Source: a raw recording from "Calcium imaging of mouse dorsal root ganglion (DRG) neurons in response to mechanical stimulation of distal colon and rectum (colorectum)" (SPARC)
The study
The collection was made to characterize how colorectal sensory neurons respond to acidic hypertonic solution and inflammatory soup, and where they lie in thoracolumbar and lumbosacral DRGs. Mechanical stimuli (distension, mucosal shear) came first.

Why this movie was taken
It is one recording of many, not chosen for what it shows. It films a live ex vivo T12 DRG, still connected to the colorectum, from mouse 20200322 (male, 18 weeks, zymosan group). VGLUT2 sensory neurons express GCaMP6f (brighter when calcium rises); widefield. Only a small share of a ganglion's neurons serve the colon. The stimulus, read from the file name, is probably graded distension (15 to 60 mmHg); onset times are not recorded. Top: fluorescence as deposited, reduced in size. Bottom: same field, aligned, each spot's rise over baseline relative to its surroundings (black none, white 4%), lightly smoothed; it hides field-wide changes, and focus shifts, movement or debris can light it up. Rings or crescents there during tissue shifts are probably dust. One frame in 12 was kept (175 of 2100, about 35 s, timed from this mouse's other recordings), so brief events can be missed. Scale unknown.

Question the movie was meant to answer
Do any neurons in this ganglion change their calcium signal during the stimulus, and if so which and when?

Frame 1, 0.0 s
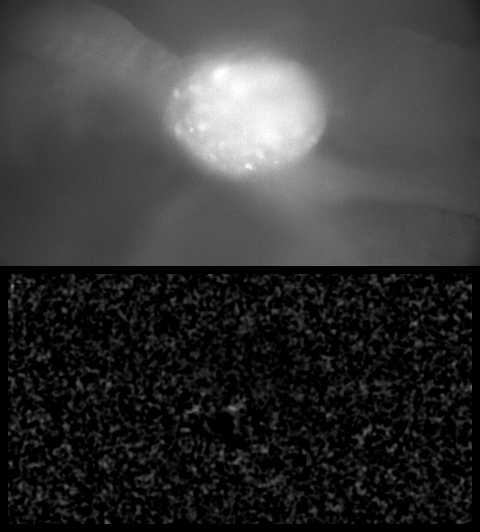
The ganglion holds the cell bodies of sensory neurons whose axons split, one branch running to peripheral tissue and the other to the spinal cord. It appears as a bright oval between paler bands that are probably its spinal nerve and dorsal root. In colonic afferents, wall stretch is known to open mechanically gated channels at the endings. If the depolarization reaches threshold, action potentials travel toward the cord and also invade the soma, where voltage-gated channels admit calcium and GCaMP6f brightens. Distension therefore tests which somata receive traffic from the gut, and at what pressure. Zymosan is used to sensitize colonic afferents, so thresholds may be lowered here, though one recording cannot show that.

At the start, the ganglion appears to be largely at rest. Some somata stand out as bright spots, mostly along its margin, but steady brightness mainly reflects how much GCaMP6f a cell holds, its resting calcium and its depth; it does not show firing. Out-of-focus light from packed, deeper neurons blurs the centre. The relative-change map shows mostly noise, with only a faint patch beside a darker area in the lower part of the ganglion. That pairing could be slight tissue displacement or a weak calcium difference, so no neuron can yet be called responsive.

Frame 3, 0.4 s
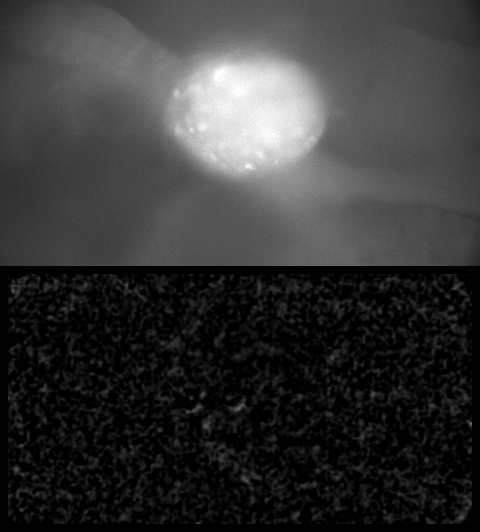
The ganglion still appears to be at rest, with no soma showing a convincing calcium rise over this 0.4 s. The same margin neurons stay bright at about the same level, as expected if their brightness reflects GCaMP6f content and resting calcium rather than new firing.

The faint patch from the first note has become a thin crescent, and a second crescent of similar curvature and orientation lies nearer the ganglion's edge. A soma filling with calcium should brighten across its rounded body, so two matching arcs probably come from dust as the tissue shifts slightly, which makes the first note's weak-calcium reading less likely. A dim spot at 0.2 s lay just beyond the ganglion's edge and had faded by 0.4 s, so it is poor evidence for a neuron.

Either distension has not begun or no visible neuron has yet fired enough to be detected; these frames cannot separate the two.

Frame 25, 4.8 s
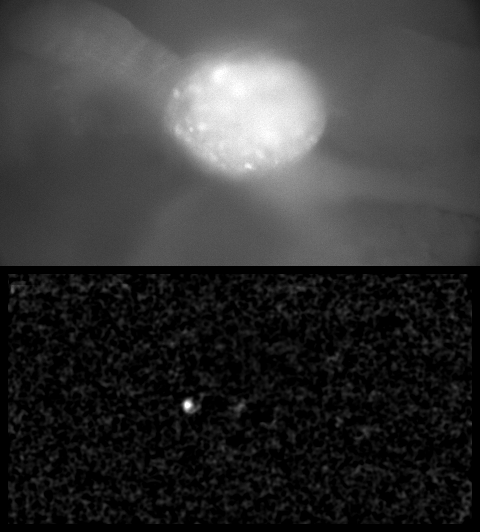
One neuron at the ganglion's margin, on the side with many bright somata, has probably begun to fire and is accumulating calcium. Its compact, rounded signal is rising by 0.8 s, clear by 1.2 s and stronger by 1.8 s, dips slightly at 2.6 s, then climbs to its brightest near 4.8 s, about 5% over baseline. A single spike would probably give a smaller rise that decays; this sustained climb suggests repeated spikes invading the soma, so that calcium enters faster than pumps and mitochondria clear it. The second crescent barely changes and the ganglion is still, so movement past dust does not explain the growth.

Another neuron, across the ganglion, probably fires a weaker, shorter burst. A soft patch appears there about 2.8 s, reaches roughly 1.5% over baseline by 3.2 s, flickers, and is nearly gone by 4.8 s. Its broad, unsharp outline suggests a soma below focus, and its rise without any movement favours calcium, although it is only a few times the noise.

Distension-sensitive colonic afferents would fit, but spontaneous firing would too, since stimulus onset is unknown.

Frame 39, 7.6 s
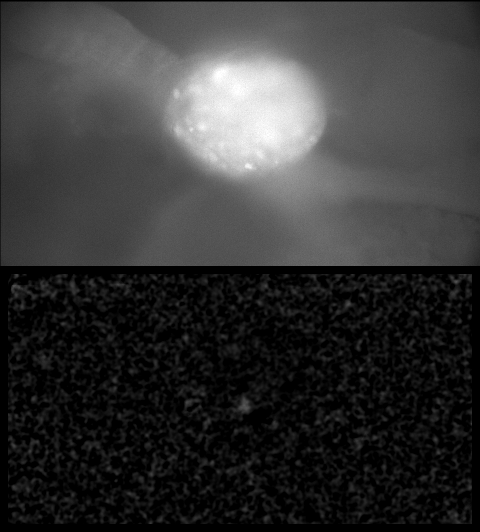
The margin neuron has probably stopped firing, or slowed sharply, and is clearing its calcium. Its soma stays near peak at 5.2 s, is dimmer by 5.8 s and then fades steadily, to about half its peak by 7.0 s and about a third by 7.6 s, where it is hard to tell from noise by eye. Once spikes stop opening the soma's voltage-gated channels, membrane pumps, the endoplasmic reticulum and mitochondria remove calcium faster than it enters. GCaMP6f then releases its calcium and dims, so a half-fall over about 2 s reflects clearance plus sensor kinetics, perhaps with a few late spikes slowing it, and clearance is not yet complete.

A smooth rise and fall in one fixed, compact soma strengthens the case for a calcium transient. The ganglion shifts very slightly from about 6.6 s, which turns the inner crescent into an irregular patch; the neuron's decline began more than a second earlier, so the shift did not cause it, and the patch is probably dust rather than a second responder. No other neuron convincingly joins.

The decline could mean adaptation, falling pressure or the end of a spontaneous burst.

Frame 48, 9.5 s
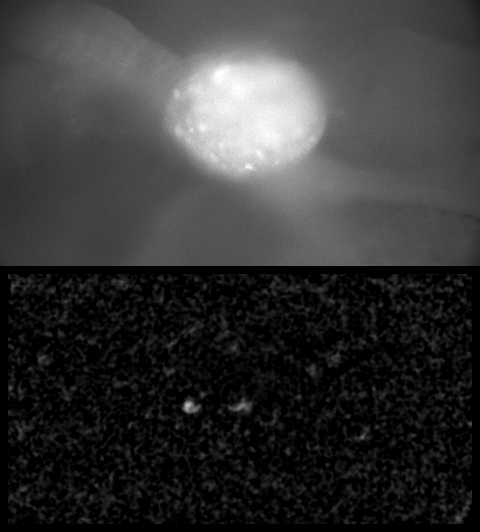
The same margin neuron probably fires a second burst. It finishes clearing its first calcium load by about 9.0 s, then brightens within 0.4 s: a small ring or crescent forms at 9.3 s, and by 9.5 s a compact core has filled in, already at about two thirds of its first peak. So steep a climb fits a volley of spikes admitting calcium through voltage-gated channels much faster than the soma clears it, and a more abrupt start than its first, slower rise.

The inner crescent sharpens over the same interval and faint patches appear outside the ganglion, where no sensory somata are expected, so the tissue also moves slightly. That movement amounts to only a small fraction of the soma's width. The inner crescent brightens by well under 1% while the margin soma gains about 3%, and its signal stays centred on the same soma once the shift is allowed for. Movement past dust can shape the faint ring beside it, but it is too small to account for the core.

The burst begins after the earlier slight displacement has ended. Distension could both tug the preparation and excite a colonic afferent, but nothing here ties the two together.

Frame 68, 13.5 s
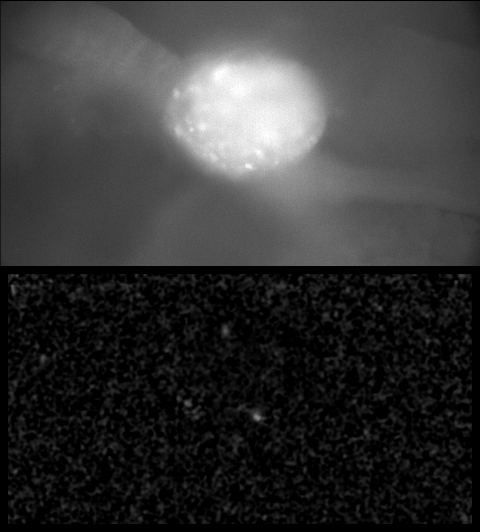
The margin neuron completes the main part of a second burst and only partly clears its calcium. Its core is brightest around 10.1 s, nearly as strong as in the first burst, fades through 10.9 s and reaches about a third of that by 11.7 s. A smaller rebound near 12 s suggests a few more spikes before the signal sags again, still above its resting level at 13.5 s. Over the same time the inner crescent changes little, as it should if it is dust and the soma is filling with calcium. The rise is quicker than the first and the peak shorter, which suggests a more compact volley.

A second neuron probably joins deeper in from the margin. Its soma begins to brighten about 11.1 s and becomes a compact spot by 12.9 s, roughly 3% over baseline and still present at 13.5 s. The arc seen there at 12.1 s lies beside it and fits the rim of a dust shadow as the ganglion is nudged, but the spot stays when the ganglion is back in place by 13 s. A fainter patch beside a bright soma on the opposite side reaches about 2% near 13.3 s; it may be another weak transient or that soma's edge.

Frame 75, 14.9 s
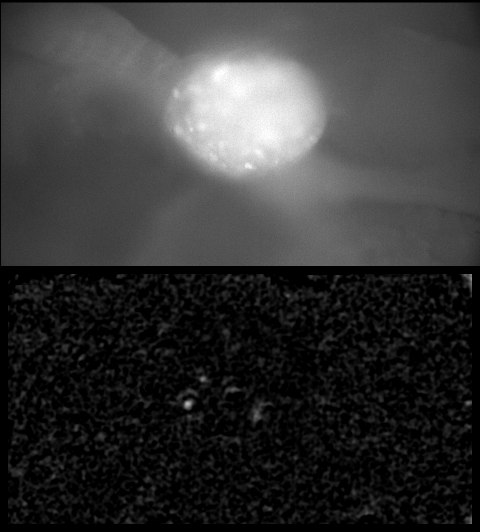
The margin neuron probably fires a third burst. Its signal is at its weakest around 14.1 s, never having fully cleared, then brightens into a compact core by 14.5 s and is still climbing at 14.9 s. Renewed calcium entry through voltage-gated channels fits, because the core lies on the same soma as in the first burst and the arc beside it changes little.

The ganglion is displaced from about 13.5 s and is held there, so arcs appear or change curvature at the margin and inner sites. These arcs fit fixed dust shadows, and allowing for them leaves the margin rise almost unchanged. Mechanical pull and firing therefore coincide here; a stretch that excites this neuron's endings is possible, but its first burst began with no displacement at all.

A small spot deeper in from the margin also emerges by 14.3 s and reaches about 1.3% over baseline. It is compact rather than curved, so it may be another, weaker neuron starting to fire, although it arose with the shift. The second candidate neuron dims by about a quarter after 13.5 s but stays on its soma, so it could be holding a reduced calcium load.

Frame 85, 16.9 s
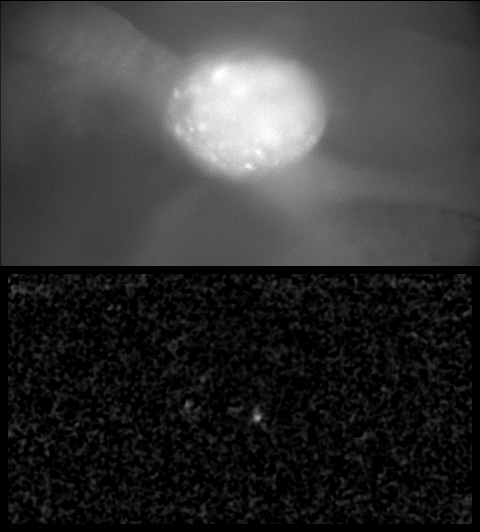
The margin neuron's third burst peaks and begins to clear. The soma is brightest around 15.9 s, about 4% over baseline and close to its earlier peaks, then falls to roughly half by 16.9 s. A fall at this pace resembles the decline after the first burst, so pumps and organelles clearing calcium once spikes slow can account for it.

The small spot deeper in peaks at nearly 2% around 15.7 s and fades alongside it. The ganglion slides back toward its earlier position from about 16.3 s, erasing the nearby arcs, so the dust signals vanish by movement while the two somata dim over a longer time. Two neurons brightening and fading nearly together during one displacement could share a mechanical drive from the gut, but local tugging or coincidence would look similar.

The second candidate neuron strengthens from about 16.1 s, tightening from a diffuse patch beside a bright soma into a compact spot of more than 3% by 16.9 s. It brightens as the displacement signals around it disappear, which favours calcium over dust, although a lasting focus change in a bright soma remains possible.

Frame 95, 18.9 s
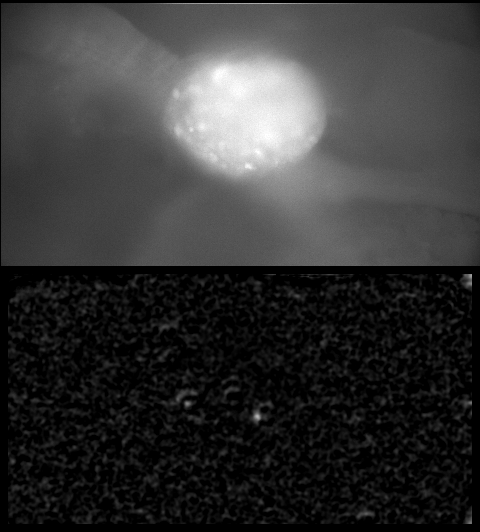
The second candidate neuron, deeper in from the margin, probably still holds raised calcium. Its signal stays at the same bright soma from 16.9 to 18.9 s, though it looks elongated between 17.9 and 18.5 s and does not clearly grow. A plateau of this kind could mean that ongoing spikes admit calcium about as fast as pumps and organelles remove it.

The ganglion moves during this time. It rests near its original position until about 18.3 s, jerks briefly one way at 18.5 s and then swings the other way by 18.7 to 18.9 s, so the matching arcs at the margin and inner sites strengthen and then reverse curvature, as expected when tissue moves past fixed dust. The second neuron's signal is the same in all three positions, which favours calcium over dust, although a lasting focus change in a bright soma remains possible.

The margin neuron finishes clearing its third burst, reaching its lowest level around 18.3 s with no distinct core. A small one at 18.9 s arrives with the swing, so a fourth burst cannot be claimed.

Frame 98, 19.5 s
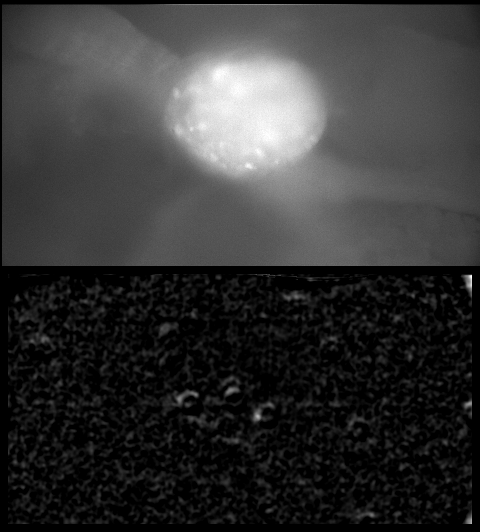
The ganglion is mainly being moved over this 0.6 s, and no neuron shows a convincing new calcium rise. The arcs at the margin and inner sites brighten together while keeping the same curvature, and faint patches strengthen outside the ganglion, where no sensory somata are expected. Shared tissue displacement past dust explains this better than several cells firing at once.

The margin neuron's small core shrinks and nearly merges into its arc by 19.5 s. It appears with the jerk and changes with the arcs rather than building into a rounded signal, so it was probably not a burst.

The second candidate neuron stays bright at its soma without growing, about 3% over baseline, which could be a calcium plateau maintained by ongoing spikes. A similar arc sharpens right beside it, but that arc fits the edge of a neighbouring dust shadow and the soma's signal hardly changes as the arc grows. The two are therefore probably separate, and a signal that outlasts this arc would strengthen the calcium reading.

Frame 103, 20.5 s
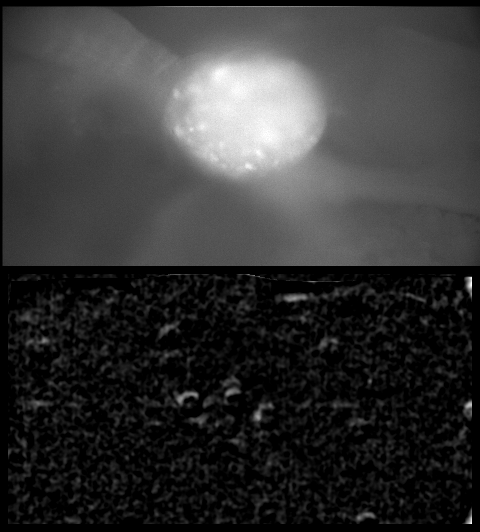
No neuron shows a convincing new calcium rise, and the ganglion is drawn progressively further from its resting position. Arcs of the same orientation persist at the margin and inner sites, while similar ones sharpen outside the ganglion, beyond any sensory somata. Shared displacement past fixed dust explains this better than firing. The shift grows by about two fifths over this second without reversing, as a sustained and slowly yielding pull on the attached tissue would produce, though passive drift of the preparation could look similar over so short a time.

The margin neuron shows only its arc, without the compact core that marked its bursts, so renewed firing is not supported.

The second candidate neuron's spot dims modestly after about 19.7 s and touches the neighbouring arc by 20.5 s, yet most of its signal remains on the soma. Slightly slower firing could let pumps and organelles lower its calcium, but the growing displacement may also move the cell a little out of focus. The test against the arc is still open, because the tissue has not yet returned.

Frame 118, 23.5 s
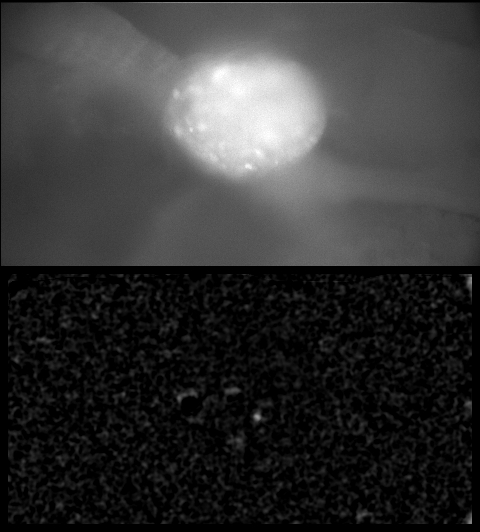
The second candidate neuron, deeper in from the margin, now has a better case for raised calcium, because its signal outlasts the tissue displacement. The arcs at the margin, inner sites and outside the ganglion hold from 20.5 to 22.9 s, then fade together by 23.5 s, as expected if the ganglion moves back toward its earlier position. The arc beside the second neuron fades too, leaving a compact spot on its bright soma, much as at 16.9 s. This passes the test I set, in one frame so far. Ongoing spikes could be keeping calcium entry close to clearance, although a small lasting focus offset would also leave a steady spot.

The margin neuron shows only its weakening arc, without a core, so renewed firing is not supported. A patch near the ganglion's lower edge brightens around 22.5 s but fades with the arcs, so it is probably displacement rather than a third responder.

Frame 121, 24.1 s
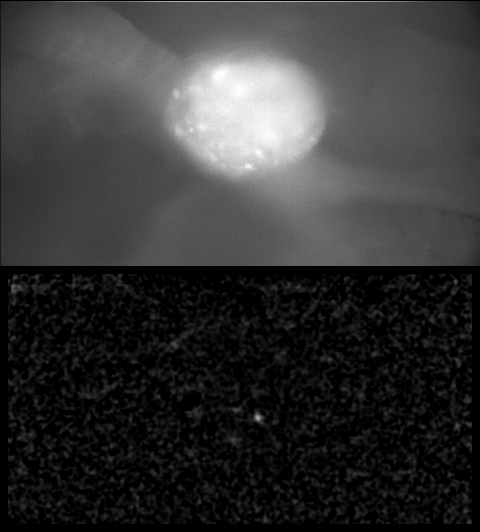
The second candidate neuron, deeper in from the margin, probably still holds raised calcium while most displacement signals subside around it. Its compact spot stays on the same bright soma from 23.5 to 24.1 s with little change in strength, so the test it passed in one frame now holds across four. If firing had stopped, GCaMP6f would probably have begun to dim, though 0.6 s is short for judging that. Continued spikes could therefore be balancing calcium entry against clearance. A small lasting focus offset in this bright cell remains the main alternative, since the signal is not growing.

The margin neuron appears to be at rest: its arc weakens by 23.7 s and is nearly gone by 24.1 s, with no core left behind. The inner arc and the patch near the lower edge fade too, supporting displacement. A faint streak along the nerve's border near the ganglion suggests that slight movement continues.

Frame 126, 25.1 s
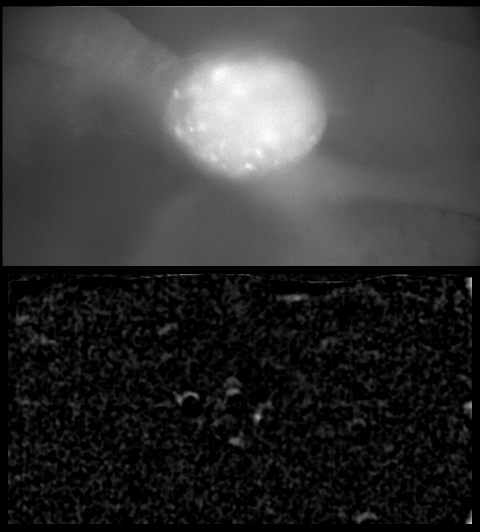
The second candidate neuron, deeper in from the margin, probably still holds raised calcium, and this interval gives its clearest test so far. By 24.9 s the arcs at the margin and inner sites have almost vanished and the ganglion lies where it began, yet the compact spot remains on the same bright soma at about 3%. Before 8 s, in that same position, the soma showed no such signal, so displacement past dust cannot explain it. GCaMP6f would be expected to dim within a few seconds if spikes had ceased, so a plateau since about 13 s, apart from modest dips, suggests that continued firing is balancing clearance. A slight lasting focus change remains possible, and without a known onset the firing cannot be tied to distension.

The ganglion is then pulled abruptly between 24.9 and 25.1 s, within 0.2 s and about as far as in the last displacement. Arcs return with the same curvature as then at the margin and inner sites, and patches appear outside the ganglion and near its lower edge. The margin neuron's arc is part of this shared shift, so it does not indicate a new burst. The second neuron's spot only elongates, probably from the same movement.

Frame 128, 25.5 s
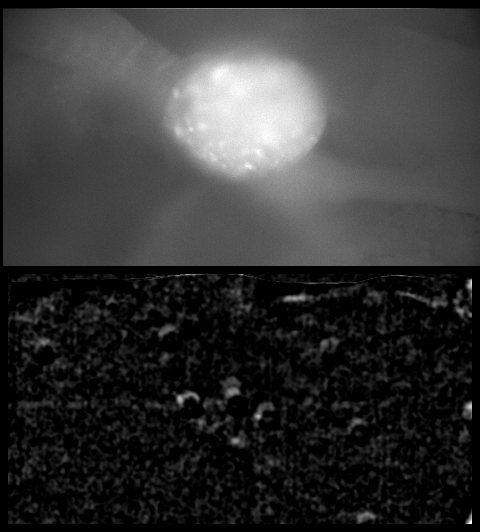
The ganglion is still being displaced, and no neuron shows a convincing new calcium rise. The arcs that returned at 25.1 s at the margin and inner sites strengthen slightly and keep their curvature through 25.5 s, while matching arcs sharpen outside the ganglion, where no sensory somata lie. The tissue has therefore not sprung back but creeps a little further in the same direction as the previous displacement. A repeated pull in one direction would fit the attached colorectum being loaded again, though that remains an inference from movement alone.

The second candidate neuron keeps its signal. Its compact spot at 25.1 s now sits at one end of an arc around a dark centre, oriented like the others. The arc fits the dust shadow next to it, whereas the bright point stays on the soma at about 2%, somewhat weaker than before the pull. Displacement out of focus or slower firing could explain the loss.

The margin neuron shows an arc that is brighter at one end, without the rounded core of its bursts. A patch near the ganglion's lower edge becomes more compact by 25.5 s, but it arose with the jerk, so firing there is unproven.

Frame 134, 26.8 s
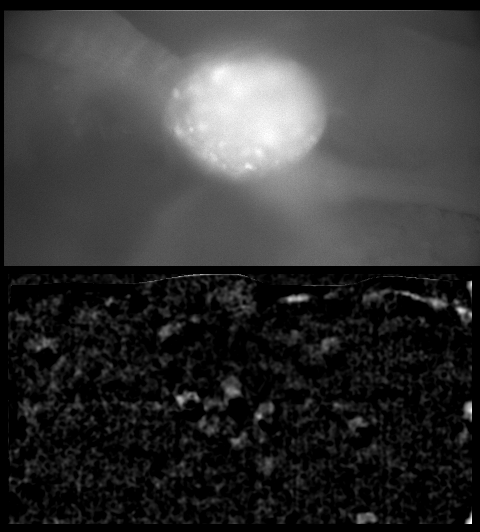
The ganglion is probably still drifting slowly while displaced, and no neuron shows a convincing new calcium rise. Arcs inside and outside the ganglion blur into irregular patches between 25.5 and 26.8 s without reversing, while a tissue border well away from it brightens into a longer streak. Calcium entering sensory somata could not produce that streak, so movement or refocusing explains the shared changes better.

The second candidate neuron's arc has partly closed into a small, uneven patch, with its bright point still on one side. Calcium retained from its earlier plateau could contribute, but the patch does not grow, so ongoing firing remains unproven. The margin neuron's arc thickens and becomes lumpy without forming the rounded core of its first transient. The patch near the lower edge dims and spreads, further weakening it as a responder. Faint mottling among nearby margin somata is too weak and poorly defined to suggest that more neurons have joined.

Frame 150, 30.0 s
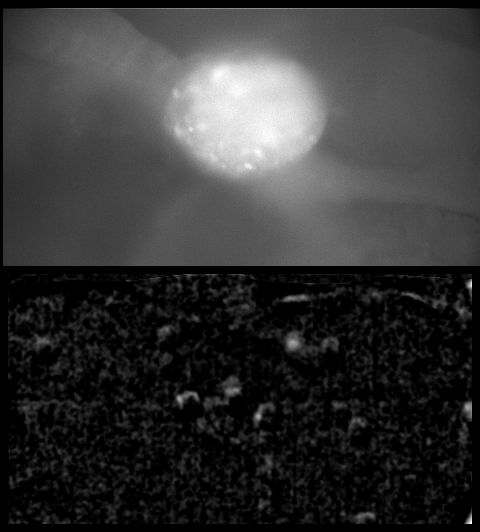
The neuron across the ganglion that flickered weakly around 3 to 4 s, counted here as the third, has probably begun to fire again and accumulate more calcium than before. A soft patch stands out there at 29.0 s, when the arcs and tissue-border streak are nearly unchanged, wavers, and becomes a compact, rounded signal of nearly 3% by 30.0 s. The soma has no sharp outline in the raw fluorescence and its signal is broader than the margin neuron's, so it probably lies below focus, its light blurred by overlying tissue. A climb over about 1 s fits repeated spikes admitting calcium faster than it is cleared.

The ganglion holds its displaced position until about 29.8 s and has started back by 30.0 s, as the streak, mottling and several arcs weaken. That could have sharpened the last step, but the rise began earlier and opposes the general fading, which favours calcium.

The second candidate keeps a bright point on its soma at about 2%, beside an open arc that fits neighbouring dust, so its plateau may continue at a lower level. The margin neuron shows only an arc. Without an onset time, distension remains a guess.

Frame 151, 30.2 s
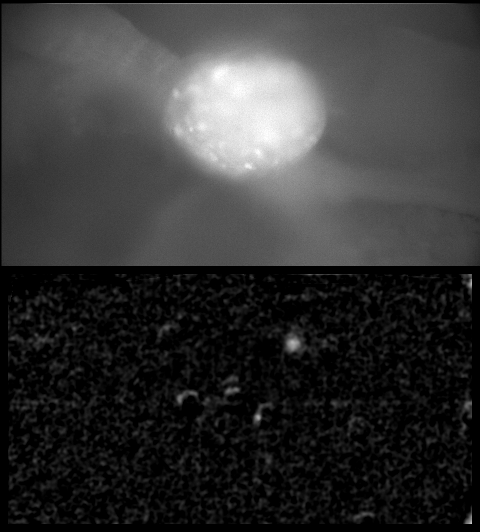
The third neuron probably still holds raised calcium, and its signal now survives a clear test against movement. Between 30.0 and 30.2 s the tissue-border streak nearly disappears and the mottling fades, as the ganglion springs most of the way back toward its earlier position. The soma's signal stays in the same place, about as bright and slightly rounder, without the hollow centre or curved edge that dust produces. Continued spikes could be keeping calcium entry at or above clearance. However, 0.2 s is also too short for GCaMP6f to dim much, so the frames cannot show whether firing continues. A local focus change is still possible in a cell this blurred.

No other neuron convincingly joins. The inner patch splits into two stacked bands and the margin neuron keeps a thinner arc without a core, more consistent with dust or displacement than with calcium filling a soma. The second candidate keeps its bright point next to a fading arc; the point strengthens slightly as the tissue returns, which suggests that displacement had been hiding part of its signal rather than creating it.

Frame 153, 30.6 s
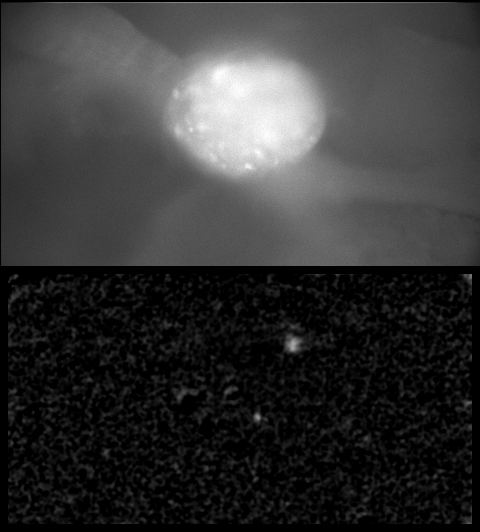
The third neuron probably still holds raised calcium, now with most displacement signals fading around it. Its compact patch stays in place from 30.2 to 30.6 s at about the same strength, while the arcs at the margin and inner sites weaken and those outside the ganglion nearly vanish. A tissue shift that erases dust arcs should not leave one rounded signal intact, so calcium entry remains the better reading. Its edge is slightly more ragged at 30.6 s, but that is no more than noise. Spikes may be continuing or may just have stopped, since the sensor dims slowly.

The second candidate loses its arc by 30.4 to 30.6 s and keeps only a small bright point on its soma, much as it did near 23.5 s when the tissue settled and at about the same strength. A calcium plateau outlasting each displacement would look like this. A lasting focus offset in the same soma would too, though it would have to be confined to this cell, since neighbouring bright somata keep nearly constant brightness. The margin neuron shows no core and appears to be at rest.

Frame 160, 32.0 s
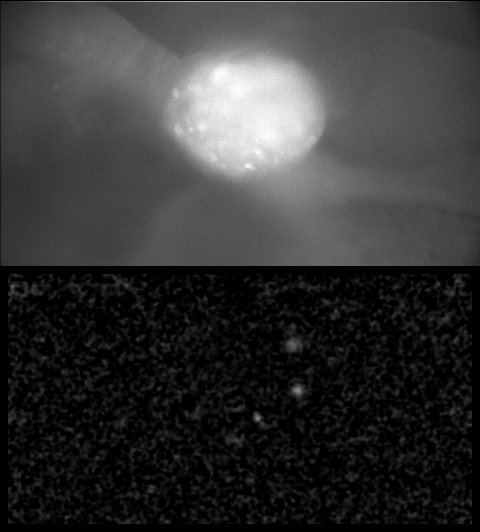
A fourth neuron has probably begun to fire, on the same side of the ganglion as the third, just as the third starts clearing its calcium. A faint spot absent at 31.4 s emerges by 31.6 s and becomes a compact, rounded signal by 32.0 s. A steady climb over about 0.5 s fits several spikes admitting calcium faster than pumps and organelles remove it. The dust arcs at the margin and inner sites are nearly gone, so movement is a weaker explanation than for earlier candidates. Like the third, this soma has no sharp raw outline and probably lies below focus.

The third neuron dims gradually from about 31.0 s but stays above noise, as expected if its firing has slowed or stopped. One soma rising while the other falls argues against a shared focus shift. The fourth starts about 1.5 s after the ganglion sprang back, so if that return marks pressure release, a threshold crossed by rising pressure would not explain it; a delayed or release-linked response, or unrelated spontaneous firing, would.

The second candidate's small point persists at about 3% without growing, consistent with a calcium plateau, but it still does not exclude a focus offset.

